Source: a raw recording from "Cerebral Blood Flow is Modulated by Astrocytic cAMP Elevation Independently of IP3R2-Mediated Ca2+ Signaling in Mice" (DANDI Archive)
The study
The authors ask whether raising cAMP in astrocytes, which wrap the brain's blood vessels, changes vessel diameter, and whether this needs calcium release through IP3 receptor type 2 (IP3R2). bPAC, a bacterial enzyme that makes cAMP under blue light, is expressed in mouse cortical astrocytes by AAV.

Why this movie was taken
One of many recordings comparing IP3R2 knockout and wild-type mice; it was not chosen for what it shows and may be uneventful. It shows an awake female IP3R2 knockout, 16 weeks, somatosensory cortex from above, one-photon macroscope. Albumin-mScarlet labels plasma, so surface vessels are bright; cAMP and calcium are not shown. Left: fluorescence. Right: smoothed change from the first 14 s, -5% (black) to +5% (white), mid-grey none. Bright lines along both walls mean widening, dark lines narrowing, one of each movement; slow even brightening can be background bleaching. Blue light 14.2-15.2 s; dimming of all vessels then is light leak. Excerpt, 0-89.4 s, 150 frames, 0.6 s apart, each averaging 3 raw frames; sideways shifts corrected, broad brightness changes divided out. Scale not recorded.

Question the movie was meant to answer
In a mouse lacking IP3R2, does the diameter of surface vessels change after the blue-light pulse, and if so in which direction, when and in which vessels?

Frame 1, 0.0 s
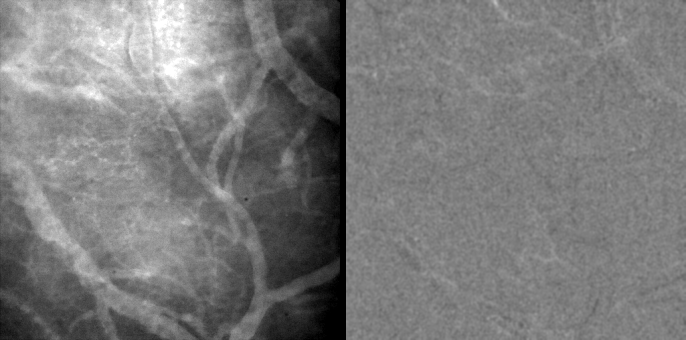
The pial vessels on the surface of this awake mouse's somatosensory cortex are at rest, about 14 s before astrocytes receive their light pulse. Albumin-mScarlet fills the plasma, so each bright band reports a vessel's lumen: broad trunks joined by branches, narrower vessels running between them, and a haze from out-of-focus vessels below. Width and branching alone do not securely separate arteries from veins, but the broad trunks are probably veins.

Arterial smooth muscle sets diameter by its degree of contraction, and in awake animals this tone fluctuates spontaneously with arousal and vasomotion. Veins lack a strong muscle coat and change more slowly and passively. Astrocyte endfeet wrap the arterioles that dive into the cortex, and can release signals that adjust tone. Blue light will make bPAC produce cAMP in astrocytes; because this animal lacks IP3R2, the main route for calcium release from astrocyte stores, any response would have to be possible without it.

At this moment the change map is almost uniformly mid-grey, so diameters sit near their baseline average. Faint pale traces along a few vessels, clearest on a short segment at the top edge, are not matched pairs along both walls and probably reflect slight movement or plasma fluctuation.

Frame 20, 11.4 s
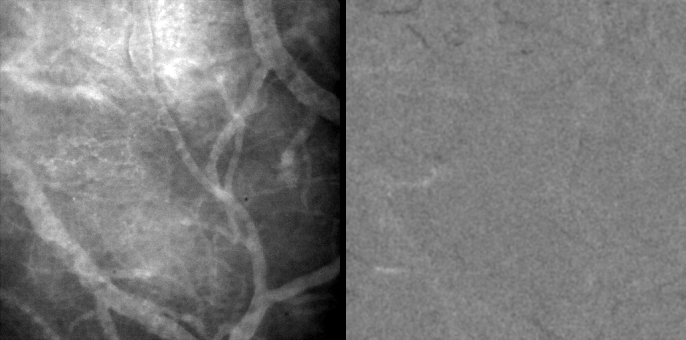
The probable arterial tree already swings in diameter before any light. At 4.2 s the tissue takes on a fine relief and several vessels show one pale and one dark wall, as a small brain movement would produce. By 5.4 s both walls of the right-hand side branch are pale, and pale lines follow the central vessel and its fine left branches. The central vessel and side branch are then about 5-7% wider than rest, where frame-to-frame spread is about 2%, and they are back near rest by 6.6 s. The broad trunks do not widen.

At 7.8 s thin dark lines replace the pale ones and these two vessels are 3-5% narrower; a weaker version follows at 9.6 s and is nearly gone by 11.4 s. A brief smooth-muscle relaxation followed by contraction fits awake vasomotion or a twitch with arousal, and marks this tree as arterial.

Pale segments in small vessels near the left trunk at 11.4 s probably reflect passing plasma filling or focus. bPAC has not yet been activated, so a light response must exceed or outlast these spontaneous swings.

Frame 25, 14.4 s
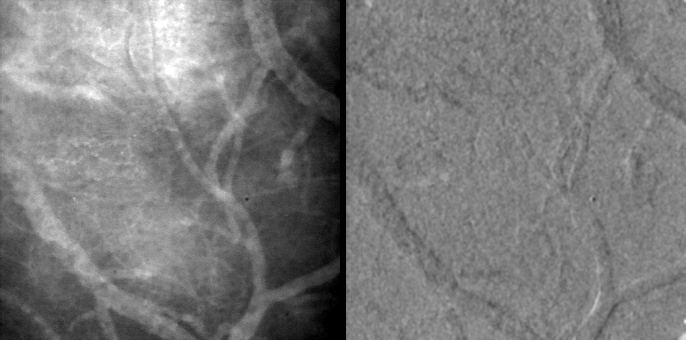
The blue pulse has just begun, so bPAC in the astrocytes should now be starting to convert ATP to cAMP, although cAMP itself is not shown. The vessels have not yet given a readable answer. Up to 13.8 s they held their resting diameters, with only a small vessel near the left trunk flickering in plasma signal. At 14.4 s both broad trunks, the central vessel and its side branch all darken together across their lumens. Such a sudden, shared drop is expected from blue light leaking into the image and lowering contrast, not from constriction, which would darken paired walls.

A pale line along one wall of the lower central vessel, with the other side dark, fits a slight shift better than widening. Fainter pale edges on the branches above it cannot be interpreted during the leak. Any astrocyte signal must still reach smooth muscle and change its tone, probably over seconds, so the test begins once the light is off.

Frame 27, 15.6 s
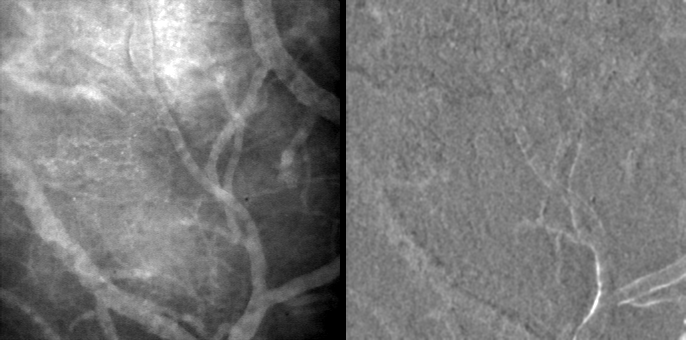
The central branching vessel and its right-hand side branch dilate briefly just after the blue pulse begins. They are already about 6-8% wider at 15.0 s and reach about 11-13% at 15.6 s, roughly twice the swing at 5.4 s. Pale lines run along both walls of the side branch, whose walls move apart in opposite directions. On the lower central vessel the line is strongest on one wall, because the cortex has also shifted slightly; its width was still at rest at 14.4 s.

The broad trunks regain signal without measurable widening, as expected of veins, so smooth muscle is relaxing in a probable artery and its branches. If astrocytic cAMP is the trigger, the signal does not need IP3R2. But the tissue moved at 14.4 s, much as it did before the 5.4 s dilation, and in other awake mice running dilates pial arterioles with an onset of about 0.6 s (PMC7556878). Blue light can also dilate surface arterioles, but not veins, without any opsin (PMC5290324). Startle, arousal or light acting directly on muscle therefore fit so fast a start at least as well.

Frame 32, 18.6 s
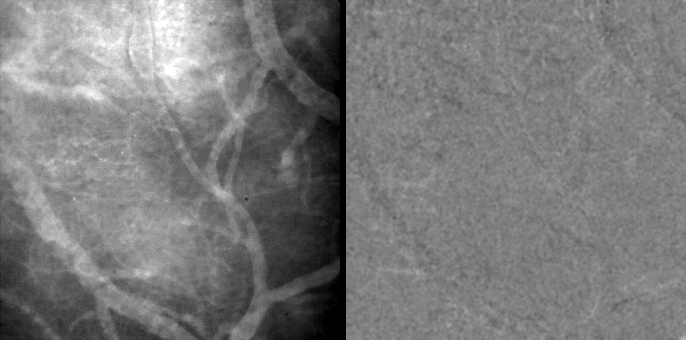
The dilation of the probable arterial tree subsides quickly. The central vessel and side branch are about 7% wider than rest at 16.2 s, 5% at 16.8 s and 3% at 17.4 s, and back within resting spread by 18.0 s, about 3 s after the pulse ended. The pale lines fade from the upper branches first and linger longest on one wall of the lower central vessel. At 18.0 s the side branch has one pale and one dark wall, so local brain movement remains after the widening has gone. The curved vessel in the upper left corner also brightens across its lumen at 16.8-17.4 s, through filling, focus or slight widening.

Smooth muscle therefore relaxed for only about 3 s. In neurons, bPAC's cAMP signal peaks about 1.2 s after a brief flash and takes about 10 s to fall by half (PMC8522238); if astrocytes behave similarly, cAMP is still raised here while arterial tone has already recovered. That fits a startle, arousal or direct light effect better than tone that follows cAMP. A slower response without IP3R2 remains possible, but neither the probable artery nor the broad trunks show one yet.

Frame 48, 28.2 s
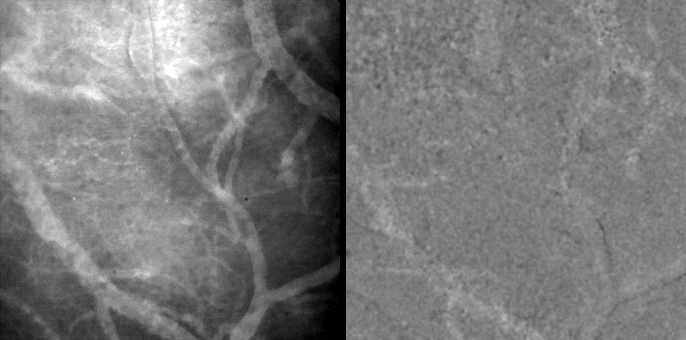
The surface vessels still show no sustained diameter response about 13 s after the pulse ended. The lower central vessel and its right-hand side branch carry dark lines at 22.8-23.4 s, when they are about 3% narrower than rest, and again at 28.2 s. Such narrowing is no larger than the swings before the light, so it fits ordinary vasomotion with some movement mixed in.

The more striking change is near the top. From 19.2 to 25.2 s dark lines follow a hazy vessel in the upper left, and a separate dark curve runs toward the right trunk; both are nearly gone by 28.2 s. The curve has no pale partner, as a simple displacement would give, so a slender superficial vessel that narrows or carries less plasma signal is a reasonable guess. In other awake mice most dural vessels constrict during running (PMC4181491), but nothing here identifies this one as dural, and a focus change remains possible.

The left trunk, and more weakly the right, brightens across its lumen rather than along paired walls, so more plasma signal, a focus change or background bleaching explains it better than venous widening. A slower response remains possible.

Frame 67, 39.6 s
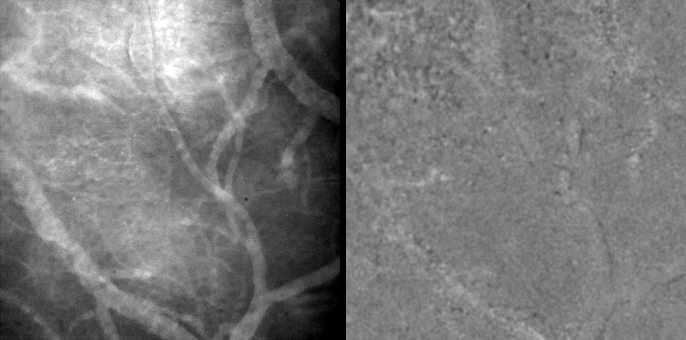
The central vessel and its right-hand side branch show no sustained response 25 s after the pulse, only small swings about rest. At 30.0 s pale lines run along both walls of the side branch and along much of the central vessel, and both are about 3-4% wider; they are near rest again by 31.8 s. At 33.0 and 35.4 s thin dark lines replace them and the same vessels are about 3% narrower, with fainter lines at 37.8-39.6 s.

No light preceded the 30.0 s widening by less than about 15 s, so this tree relaxes and contracts on its own. But the widening is only about a third of that at 15.6 s and barely exceeds the resting spread, so it does not explain the larger episode away. Small swings in smooth-muscle tone, from vasomotion or arousal, are the likely cause, with movement mixed in.

The left trunk stays mottled and slightly brighter without paired wall lines. The small vessel beside it brightens along its lumen at 30.6 and 39.6 s, as it flickered before the light, so passing plasma or focus changes remain likelier than dilation.

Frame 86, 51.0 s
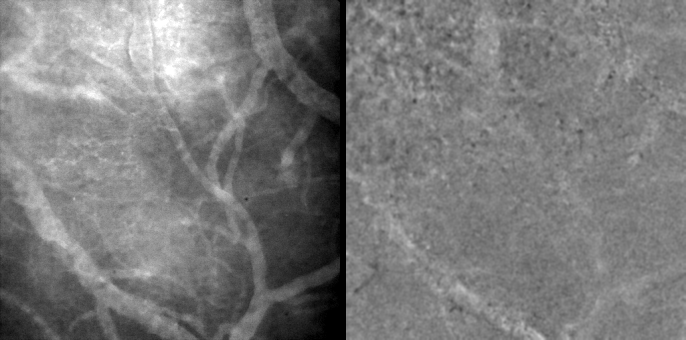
The surface vessels still show no sustained diameter change about 36 s after the pulse, so a slow response to astrocytic cAMP has not emerged in this IP3R2 knockout. The central vessel and its side branch are about 3% narrower at 44.4 s, and 3-4% narrower at 48.0-48.6 s when dark lines mark their walls, but are near rest again by 51.0 s. These reversals within seconds match the swings before the light and fit vasomotion, with brain movement mixed in, rather than steady constriction.

A pale curve between the upper left and the right trunk becomes clear at 46.8 s and weakens but persists at 51.0 s. Its upper-left part follows a thin vessel visible in the plasma fluorescence from the start, and toward the right trunk it lies where a dark curve ran earlier. A slender superficial vessel gaining plasma signal, through filling, slight widening or focus, explains this better than movement, which should pair pale with dark.

The left trunk, probably a vein, brightens unevenly across its lumen, increasingly toward one side. Shifting plasma and red-cell streams, slight movement or bleaching could explain this; without paired wall lines, it is not evidence of widening.

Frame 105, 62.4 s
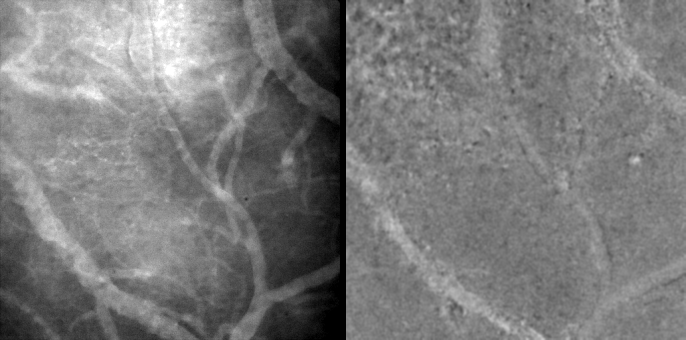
The surface vessels still show no sustained diameter change about 47 s after the pulse. The central vessel and its side branch carry pale lines and are 2-3% wider at 51.6 s, and the pale line on the lower central vessel is largely gone by 54.6-56.4 s. They pale again at 61.8 s, with the fine left branches, yet by 62.4 s thin dark lines lie along parts of their walls and the widening has gone. A reversal within 0.6 s is probably too fast for smooth muscle alone, so movement or focus contributes; any change in tone stays within the range seen before the light.

The slender curved vessel near the top keeps a raised plasma signal from 51.6 to about 59 s and then fades toward its earlier level. So long a rise in one place suits filling, focus or slight widening better than repeated movement, but it began some 30 s after the pulse and cannot be tied to the light.

Both broad trunks, probably veins, and the right-hand side branch are brighter across their lumens by 62.4 s. This fits more plasma signal or background bleaching, not widening.

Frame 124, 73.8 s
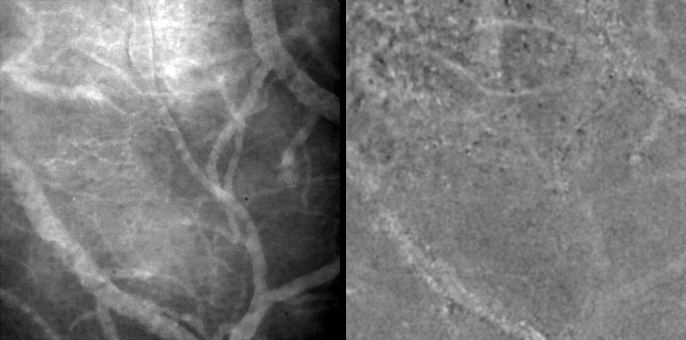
The surface vessels still show no sustained diameter change about 59 s after the pulse. The central vessel and its side branch are about 3% wider at 64.2 s and about 3% narrower at 69.0 s, and near baseline at 73.8 s, so swings in smooth-muscle tone remain small and brief, with movement mixed in.

The slender vessel that curves from the upper left toward the right trunk brightens again, most at 72.6-73.8 s, and a second pale line appears nearer the top edge. Changing plasma filling, focus or slight widening could each brighten so thin a lumen, and its comings and goings argue against a delayed light response.

Both trunks and the right-hand side branch are less bright than at 62.4 s. This reversal favours fluctuating plasma signal or focus over steady bleaching alone.

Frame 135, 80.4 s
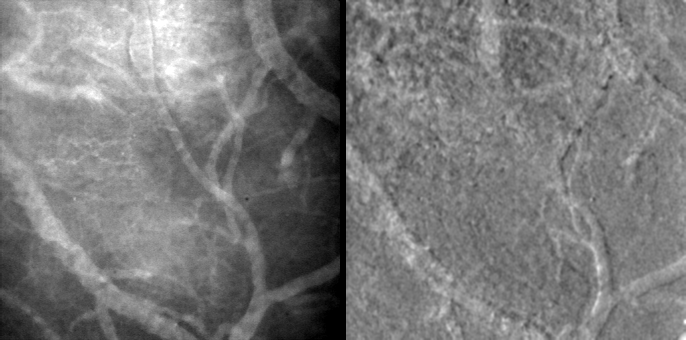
The surface vessels still show no sustained diameter change about 65 s after the pulse, and the strong pattern at 80.4 s is brain movement rather than a change in tone. The central vessel and side branch are about 4% narrower at 75.6 s, with thin dark lines, then near rest again. At 80.4 s one wall of the lower central vessel turns sharply pale while the opposite wall darkens, and the branches above and part of the left trunk show the same orientation. The two walls have moved the same way by similar amounts, leaving the width at rest. Smooth muscle relaxing or contracting should change both walls alike, and a probable artery and a probable vein would not be expected to change together so abruptly. A small twitch or postural movement of the awake mouse could shift the cortex this way.

The left trunk shows two pale strands at 76.2-76.8 s, then brightens across its lumen by 79.2 s. Shifting plasma and red-cell streams, which run side by side in veins, fit this better than brief widening. The slender vessel near the top fades after 75.0 s and partly returns, so its fluctuation continues.

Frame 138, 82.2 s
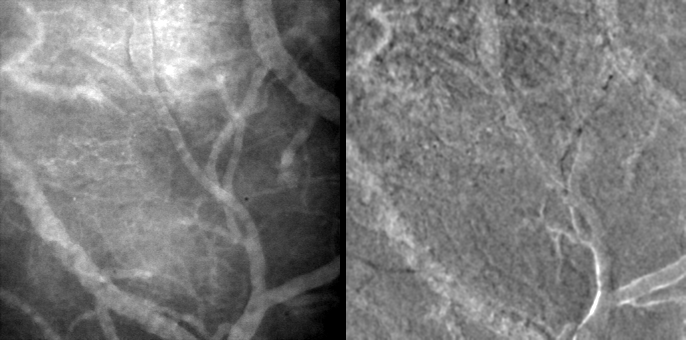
The central vessel and its right-hand side branch, the probable arterial tree, now dilate, beginning about 67 s after the pulse. The shift at 80.4 s came first, with widths still at rest; at 81.0 s both walls of the side branch turn pale and the two vessels are about 6-9% wider, and by 81.6-82.2 s about 13-14%. The lower central vessel's pale wall strengthens and the line extends into its fine left branches. The cortex stays displaced in one direction, which explains why this vessel's widening shows mostly on one wall.

The broad trunks, probably veins, do not widen, which fits smooth muscle relaxing in arteries. An upper branch of the central vessel still has one dark wall, so movement remains mixed in.

This dilation is at least as large as the one at 15.6 s, yet no light was given for more than a minute. Movement also preceded the 15.6 s episode and the smaller one at 5.4 s. The sequence favours arousal- or movement-linked dilation, or vasomotion accompanying a twitch, over a delayed cAMP effect. Persistence remains to be seen.

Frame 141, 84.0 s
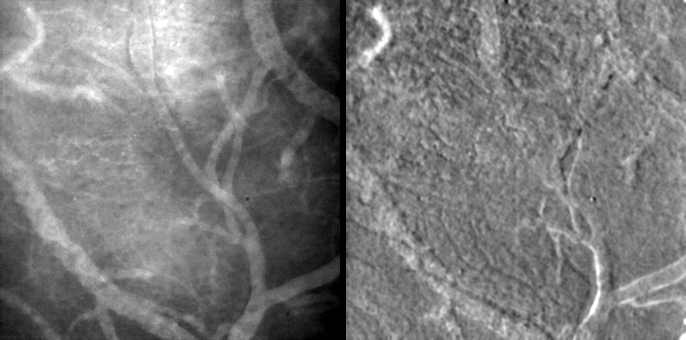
The probable arterial tree stays dilated about 69 s after the pulse, having held for roughly 3 s so far. The mean widening of the central vessel and side branch dips from about 14% at 82.2 s to 7% at 82.8 s and recovers to about 12% at 84.0 s. Both walls of the side branch remain pale throughout, and the fine left branches follow the same course, although the lower central vessel's line is still mostly on one wall. Smooth muscle is holding relaxed with some fluctuation rather than relaxing further.

Brain movement is clearly mixed in. From 83.4 s the tissue between the vessels takes on a stronger diagonal relief, and an upper branch of the central vessel keeps one pale and one dark wall, as a small displacement would produce.

The curved vessel in the upper left corner, pale since 81.6 s, brightens strongly across its lumen by 84.0 s, as it did more weakly after the 15.6 s dilation. It may be dilating too, but a tilt or focus change during the movement is at least as likely without separate wall lines. The broad trunks, probably veins, still show no paired widening. Arousal or movement-linked smooth-muscle relaxation remains likelier than a delayed cAMP effect.

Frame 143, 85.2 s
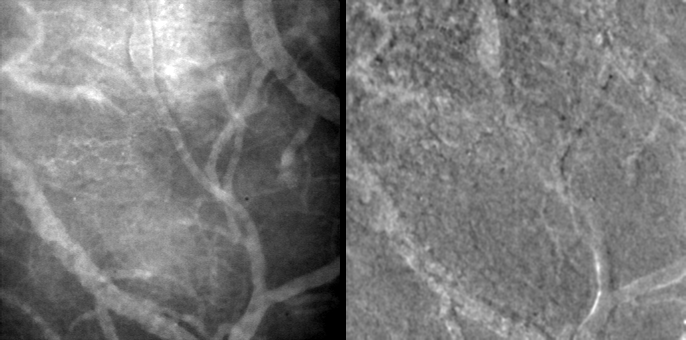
The probable arterial tree is returning toward resting diameter about 71 s after the pulse. Its mean widening halves from about 11% at 84.6 s to 5% at 85.2 s, having lasted more than 4 s. The central vessel narrows first, to about 4% above rest, while the side branch is still about 7% wider with fainter pale lines on both walls. The fine left branches lose most of their pale lines over the same frames, and the lower central vessel's line thins but persists on one wall.

The diagonal relief in the surrounding tissue weakens at the same time, so the cortex is also settling back. Movement and widening end together, but a shift alone cannot move the walls of the side branch apart, so the tree did dilate while the brain was displaced.

The upper-left vessel loses most of its brightness within about a second, which is probably too fast for smooth muscle alone and favours a tilt or focus change over dilation. The left trunk stays mottled without paired wall lines. A transient this late and short gives little support to a delayed cAMP effect.

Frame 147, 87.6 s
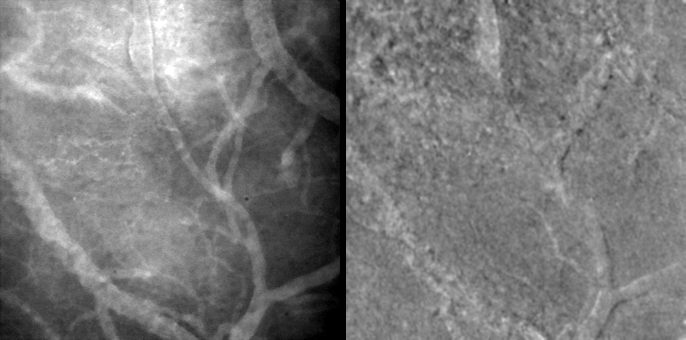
The probable arterial tree loses its remaining widening by about 72 s after the pulse, confirming a transient rather than a lasting change in smooth-muscle tone. The side branch is still about 7% wider at 85.8 s but within its resting spread by 86.4 s. The lower central vessel overshoots slightly, to about 3-4% narrower than rest at 86.4-87.6 s, a dip no deeper than those before the light. Its pale wall line fades sharply by 86.4 s, leaving a faint trace near the junction. The side branch then has a faint pale upper wall and a dark lower wall near that junction, which points to residual displacement rather than dilation.

The fine left branches, nearly grey at 86.4 s, pale again by 87.6 s while their parent vessel does not widen. Such thin lumens brighten with slight changes in plasma filling or focus, so this is probably not a new dilation. A curved pale trace beside the upper branches appears at 85.8 s, peaks by 87.0 s and largely goes by 87.6 s, again probably filling, focus or movement.

The broad trunks, probably veins, remain mottled without paired wall lines.

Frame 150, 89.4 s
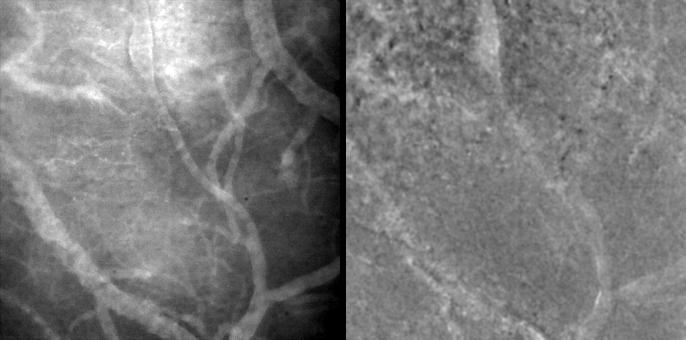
The surface vessels end the excerpt near resting diameter, about 75 s after the pulse, with no new response. The side branch's dark lower wall and a dark line on the lower central vessel persist at 88.2 s but are nearly gone by 88.8 s, as expected when a small brain shift reverses. The central vessel then becomes faintly paler across its lumen, with a short line on one wall near the junction by 89.4 s; this fits plasma signal, bleaching or focus better than dilation. The fine left branches have faded again, supporting passing fluctuation there. The left trunk gains a dark line along part of its course without clear paired narrowing.

Overall, the probable arterial tree dilated clearly but briefly twice, by about 11-13% just after the light and by about 14% more than a minute later, with smaller swings before and between; the broad trunks did not follow. So a mouse without IP3R2 can dilate these vessels as the pulse arrives, but the unprompted episodes and the accompanying movement prevent crediting astrocytic cAMP. No vessel changed lastingly. That is compatible with astrocytic cAMP needing IP3R2 to alter smooth-muscle tone, but cannot establish it: cAMP is unseen and wild-type comparisons are needed.

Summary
Smooth muscle sets the diameter of pial arteries, and astrocytes could influence that tone through their endfeet. Here blue light should raise astrocytic cAMP through bPAC, while loss of IP3R2 removes the main route for calcium release from astrocyte stores. Albumin-mScarlet shows only the vessel lumens.

Before the light, the central vessel and its right-hand side branch, the probable arterial tree, briefly widened by about 5-7% at 5.4 s, after a small brain movement, and narrowed slightly at 7.8 s. Light leak dimmed all vessels at 14.4 s, when the tissue also moved. The tree was 6-8% wider by 15.0 s, peaked at about 11-13% at 15.6 s and was back at rest by 18.0 s. From then until 80 s it swung by no more than about 4%. A second dilation of about 14% began at 81.0 s, after an abrupt brain shift at 80.4 s, and was over by 86.4 s. The broad trunks, probably veins, fluctuated in brightness without matching widening.

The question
The movie answers this partly. After the pulse the probable arterial tree does change diameter: it widens by about 11-13%, within about 1.5 s of light onset, for about 3 s. No vessel shows a sustained change in the following 75 s. The cause is not settled. The episode is larger than the pre-light one, but a slightly larger one came over a minute later without light, and brain movement preceded all three. Another recording of this mouse shows the same mixture: its probable artery widened by about 6-7% just after the pulse, about 3% near 3 s before any light, and about 9% at 32.4 s. Startle or arousal, or blue light acting directly on arterial muscle (PMC5290324), could each explain the brief response. If astrocytic cAMP caused it, IP3R2 was not required; the lack of a lasting response is compatible with a need for IP3R2. One recording without a cAMP readout cannot decide.

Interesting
1. Brain movement came just before the dilations at 5.4, 15.6 and 81.6 s. This could be arousal- or movement-linked relaxation of smooth muscle that does not need IP3R2, with the light merely startling the mouse. Confidence is moderate. Track pupil, whiskers and locomotion, with light in mice without bPAC and with sham pulses.

2. The dilation at 15.6 s ended within about 3 s, although bPAC's cAMP signal in neurons takes about 10 s to fall by half (PMC8522238). Arterial tone may not follow astrocytic cAMP in this mouse, or the signal may adapt. Confidence is low to moderate. Image cAMP in endfeet together with diameter.

3. The left trunk brightened unevenly, with two pale strands at 76.2-76.8 s. Side-by-side plasma and red-cell streams from merging tributaries could produce this, supporting a venous identity, although focus changes could contribute. Confidence is moderate. Label red cells and measure flow direction and speed across the lumen.

